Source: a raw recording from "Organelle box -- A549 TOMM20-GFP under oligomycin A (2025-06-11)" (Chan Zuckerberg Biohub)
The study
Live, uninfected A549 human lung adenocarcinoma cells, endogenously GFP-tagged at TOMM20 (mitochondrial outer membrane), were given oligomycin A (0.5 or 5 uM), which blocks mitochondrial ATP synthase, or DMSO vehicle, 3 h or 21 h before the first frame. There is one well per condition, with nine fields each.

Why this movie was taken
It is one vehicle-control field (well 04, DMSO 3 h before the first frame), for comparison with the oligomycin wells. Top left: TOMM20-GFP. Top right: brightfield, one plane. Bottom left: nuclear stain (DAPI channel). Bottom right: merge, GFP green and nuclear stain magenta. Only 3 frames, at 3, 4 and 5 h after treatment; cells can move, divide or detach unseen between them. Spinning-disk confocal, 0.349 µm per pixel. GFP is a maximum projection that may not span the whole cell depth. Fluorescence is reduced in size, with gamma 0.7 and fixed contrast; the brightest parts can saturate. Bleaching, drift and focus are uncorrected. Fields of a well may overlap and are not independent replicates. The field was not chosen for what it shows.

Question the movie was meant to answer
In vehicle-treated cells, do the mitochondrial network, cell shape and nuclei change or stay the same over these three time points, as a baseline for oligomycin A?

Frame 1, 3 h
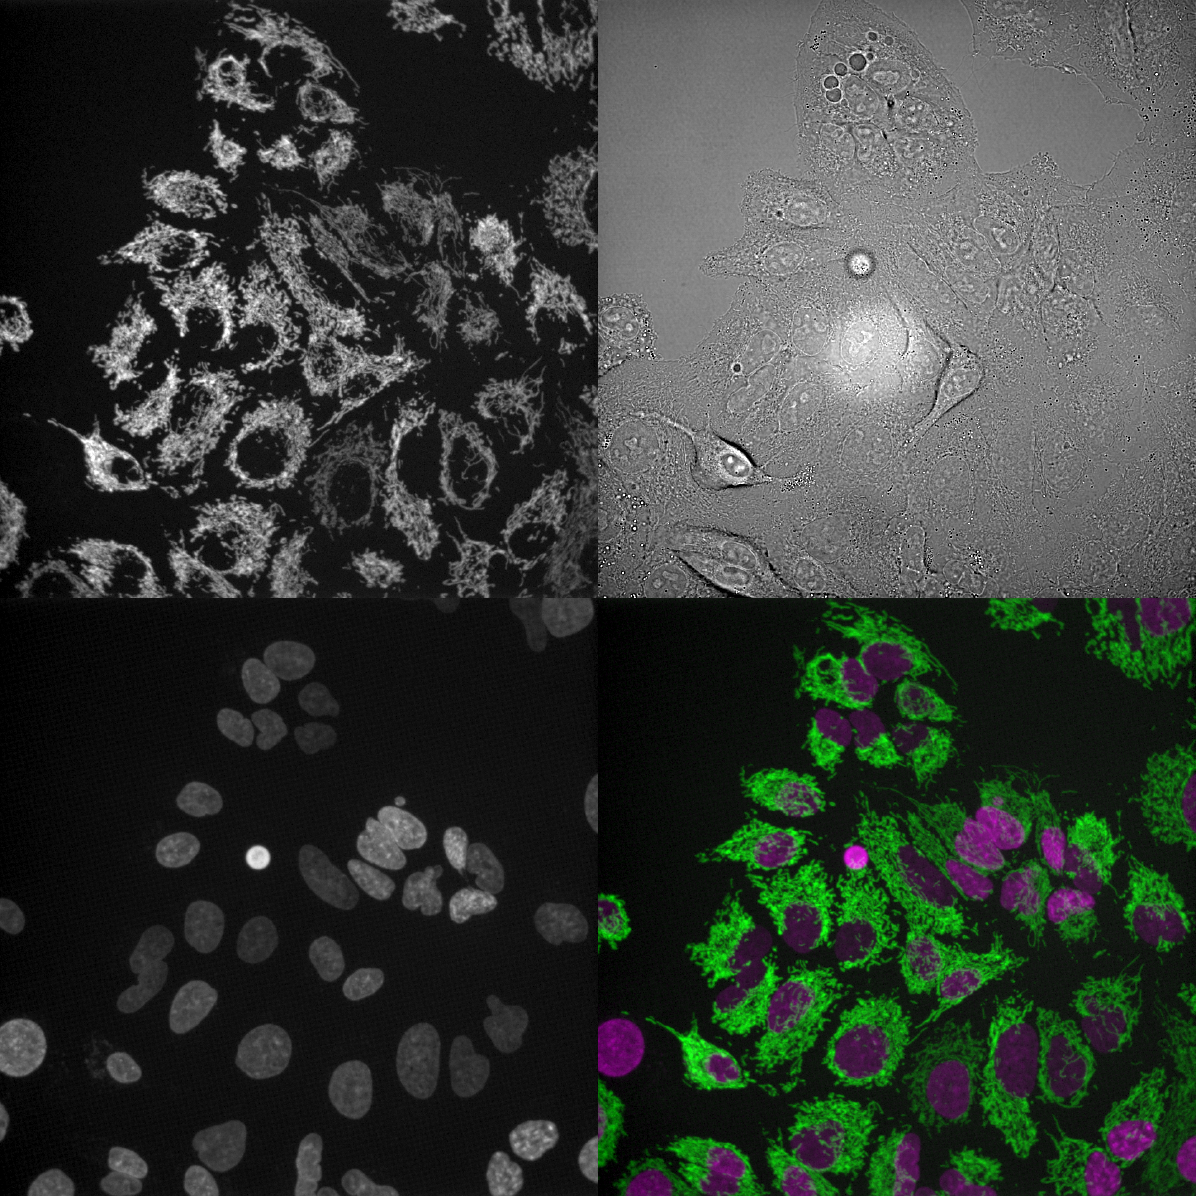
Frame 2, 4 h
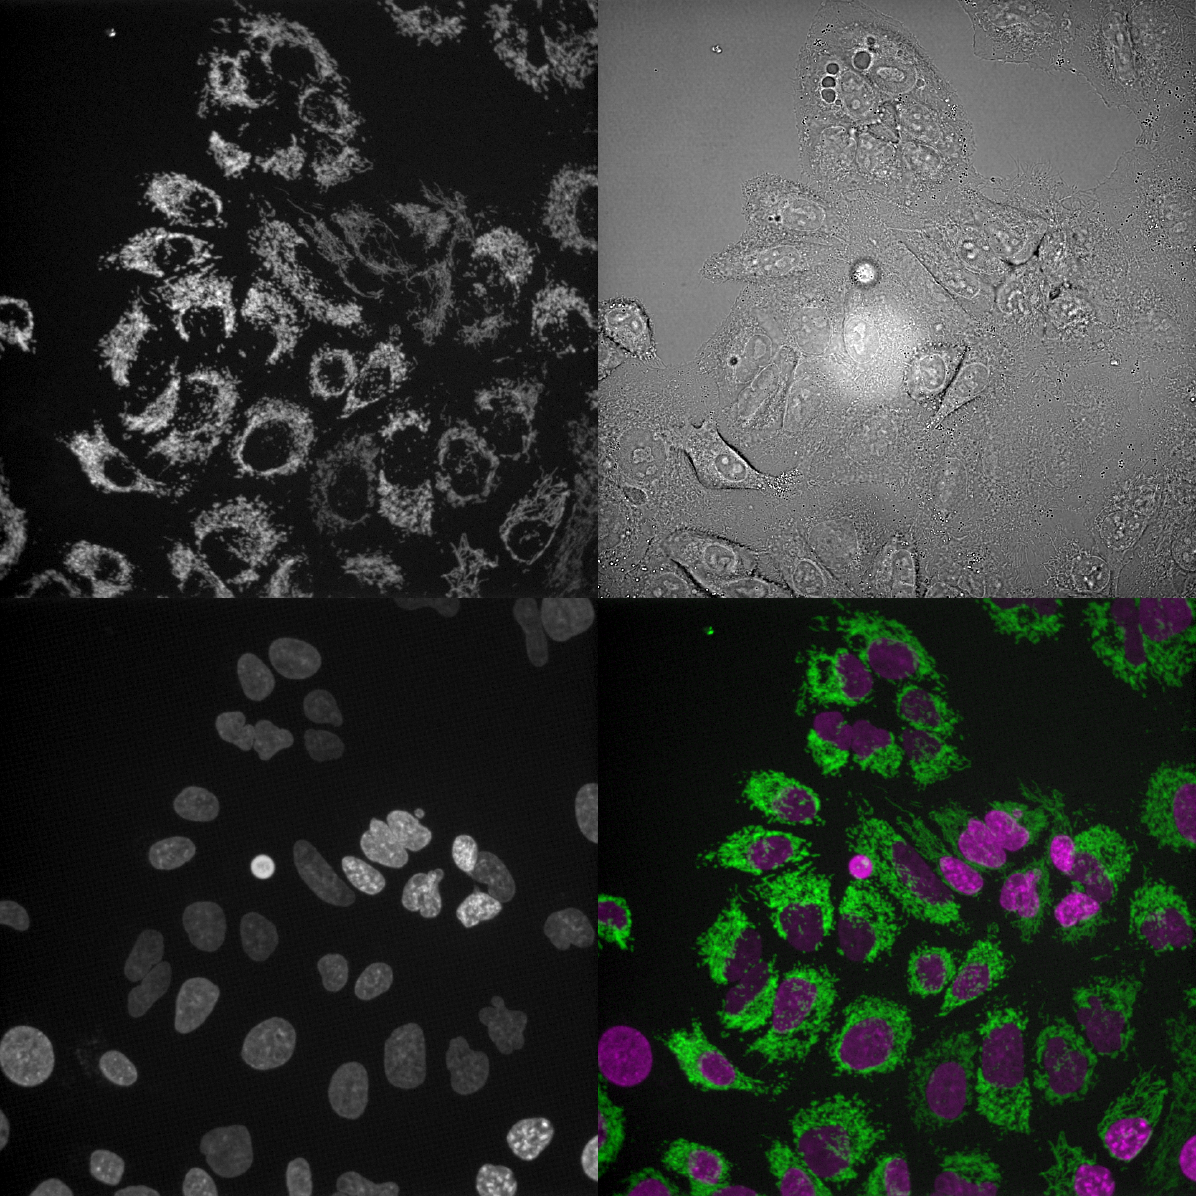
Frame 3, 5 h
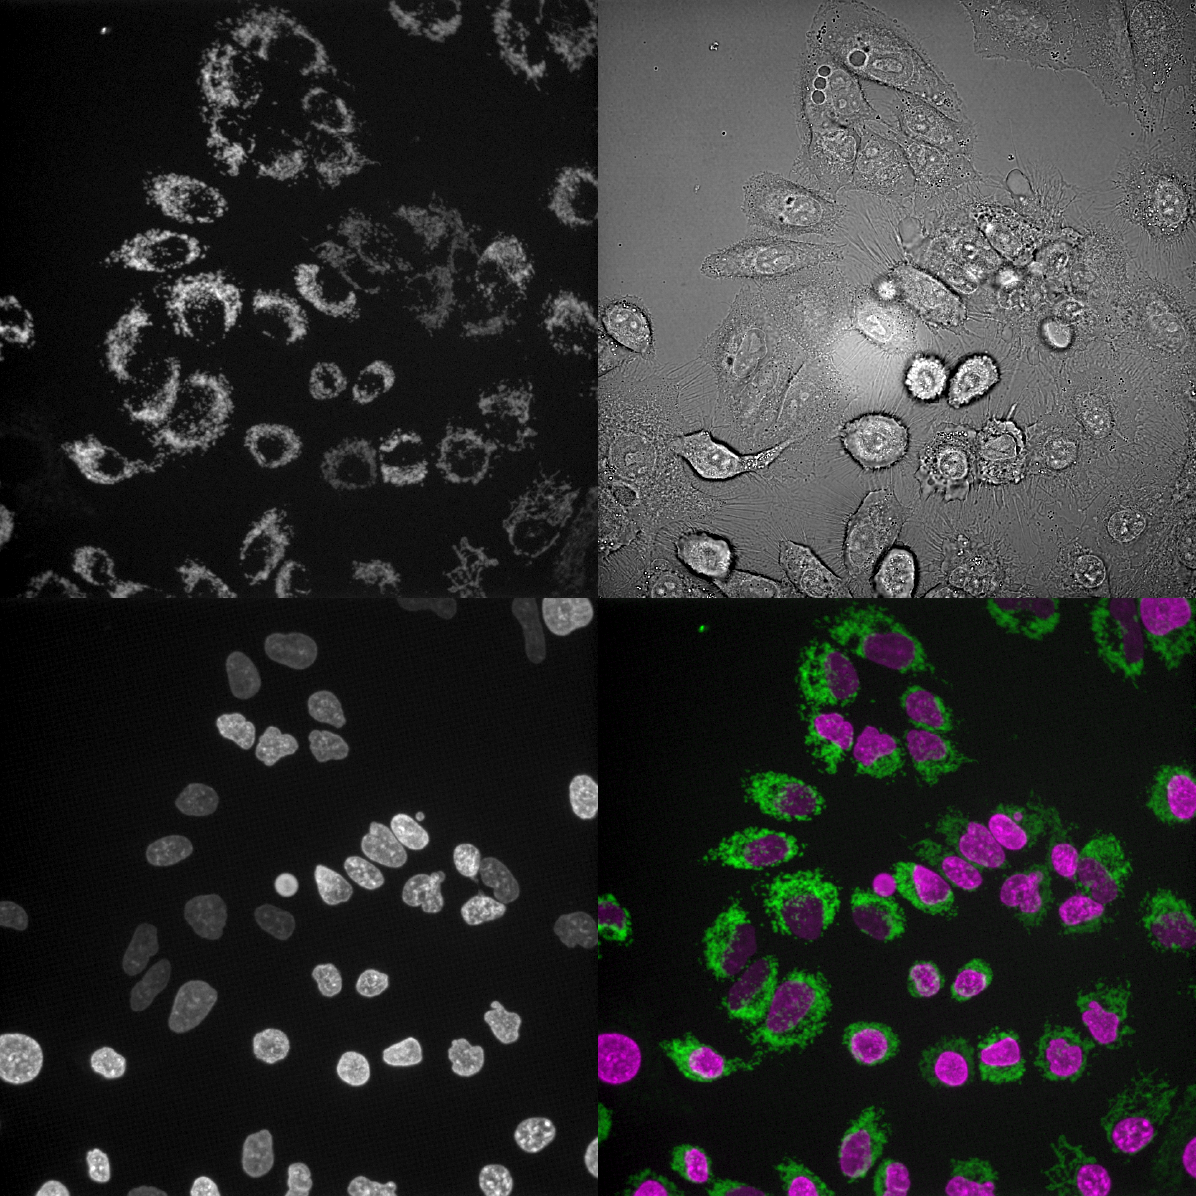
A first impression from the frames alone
Four adjoining nuclei on the island's lower and right side gain dye while the two upper nuclei stay dim, with no rounding. Seen: between 4 and 5 h four neighbouring nuclei become much brighter with little change in size, while the two upper nuclei of the same flat island hardly change. Mitochondria are short or grainy in both groups. Inference: dye entry or loss of export can switch within an hour without contraction, and the contiguous pattern suggests either a local exposure boundary or a state shared by neighbours (related cells or junctional coupling).

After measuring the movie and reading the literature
Four neighbouring nuclei brighten while two do not
In one island of six vehicle-treated lung cancer cells, four adjoining nuclei gained 3 to 5 times more DNA dye in about an hour without shrinking while two did not; this may be an early, uneven sign of imaging stress, but the cause was not tested.

What cannot be tested comes first: there is no unilluminated control, no export inhibitor or impermeant dye, and no frame between 4 and 5 h. Cause and mechanism below are inference.

What is seen holds. In one island of six vehicle-treated A549 cells, 4 of 6 adjoining nuclei gained 3.3- to 4.8-fold integrated dye from 3 to 5 h, nearly all in the second hour; 2 of 6 changed 1.26- and 0.91-fold. The four kept their area (1.03-1.18) and none was saturated. Could the image handling do this? GFP is a maximum projection; the record does not say how the nuclear panel was made. A projection or focus change could alter apparent brightness slightly, and edges of the four are a little sharper at 5 h (0.35-0.41 against 0.31-0.32), but not 3- to 5-fold beside unchanged neighbours. The movie is three complete hourly frames, with no averaging between frames stated, so simultaneous or spreading switches look the same. The island is not quiet: all six cells pull back and all six mitochondrial networks shorten.

Dye gain without shrinkage is found in 5 of 31 tracked nuclei in this field, 3 of 32, 3 of 25 and 0 of 22 in three other fields of the well, 2 of 22 in a vehicle field at 21 h, and 0 of 26 in one oligomycin field. These fields are not independent.

I favour cumulative imaging stress with cell-to-cell thresholds, at about 60%. Adjacent fields overlap by nearly half, and shared nuclei are about 15% dimmer in the main field, as prior bleaching would give. In this field early GFP loss tracks dye gain (rho -0.41, p=0.023), but not in three others. Brightening on the doubly exposed side, 9 of 16 against 3 of 15, is not significant (p=0.066). One field of the same well barely reacts. Inside the island early GFP loss is alike, so dose alone does not choose the cells. The measured tile edge does not divide the groups, though both spared nuclei lie on its less-exposed side.

Kinship or coupling is possible but weak. Neighbours resemble each other in this field, also within exposure sides (p=0.004). Without this field the effect is gone after detrending (p=0.54), and without the island it is p=0.052. Junctional spread is untested.

Loss of export would fit the brighter, more uniform oligomycin nuclei, but that is one field of one well, and the stain is unnamed. Nearest opened paper is PMC5113006, on ABCG2-dependent Hoechst differences in A549 by flow cytometry. What is left as new is one filmed example of the grouped switch. No paper accompanies the record.

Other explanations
1. Tile boundary cutting the island: about 7%. Measured edge x=311. Of the four, two are at 235 and 269 (left) and two at 317 and 314 (on the edge); both spared nuclei, 289 and 259, are left. The edge therefore does not divide the groups, though both spared nuclei lie on the less-exposed side. The row edge (y about 287 or 311) is inferred, not measured, and light spill outside the frame is unknown.
2. Shared state of related cells: about 15%. For: 2 of 2 adjacent pairs match in starting dye (54/49; 113/92) and rise (4.0/4.8; 3.3/4.0); pairing is my assignment and lineage was not filmed. In main neighbours resemble each other after a spatial trend is removed (p=0.0004) and within exposure sides (p=0.004). Against: without main no effect after detrending (p=0.54 nearest, 0.26 three nearest); main without the island p=0.052; nuclear solidity does not significantly predict rise in any field tested.
3. Gap-junction spread: about 5%, untested; hourly frames cannot show spread.
4. Unmeasured culture causes (medium, temperature, dye toxicity without light): about 11%.
5. Focus, projection, saturation or segmentation: about 2%.
6. DNA replication: under 1%; 3-5x exceeds a doubling.

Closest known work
Nearest opened: PMC5113006 (passages). Same: A549, Hoechst 33342 staining differs between cells with ABCG2 export. Differs: flow cytometry; no single cell followed through a switch, no neighbour pattern. It reports that sorted single cells regrow both states, which argues against a long-lived clonal state.
PMC12738901 (passages): near-UV light damages cultured cells; no dye-retention readout in the passages read.
PMC3599614 (passages): Hoechst imaging over 6 h in neurons that stayed viable; this counts against Hoechst imaging being generally toxic.
PMC11468280 (passages): optimised low-dose Hoechst imaging without detected phototoxicity; also counts against a general effect, at lower magnification and dose.
Abstract only: PMC11853634, phototoxic mitochondrial shape; PMC4496347, junctional bystander death after focal photodynamic injury; PMC6303304, sister-cell correlations.
Left as new: only the time-lapse case of 4 of 6 adjoining nuclei gaining dye before contraction; not found in the searches made.

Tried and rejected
Not run, because the data do not allow it: unilluminated control, export inhibitor, impermeant dye, junction blocker, lineage, z-stacks, frames between 4 and 5 h.
Row direction of the tile grid: no convincing match between 001000 and 000001 (NCC <=0.15).
GFP block maps as a dose map: confounded by cell shape and by lateral shading (GFP overlap ratio 0.94 to 1.51 across the strip).
Neighbour clustering pooled over main, 002002 and 000001: p=0.0003 raw, 0.005 detrended, but driven by main.
Position: Fisher p=0.066; distance from centre rho 0.32, p=0.08 in main. Starting brightness correlates with rise in main only (rho -0.48, p=0.006), partly expected from regression to the mean.
Earlier statement that no oligomycin nucleus rises >2x holds for integrated dye only. Several tests were run without correction for multiple testing.

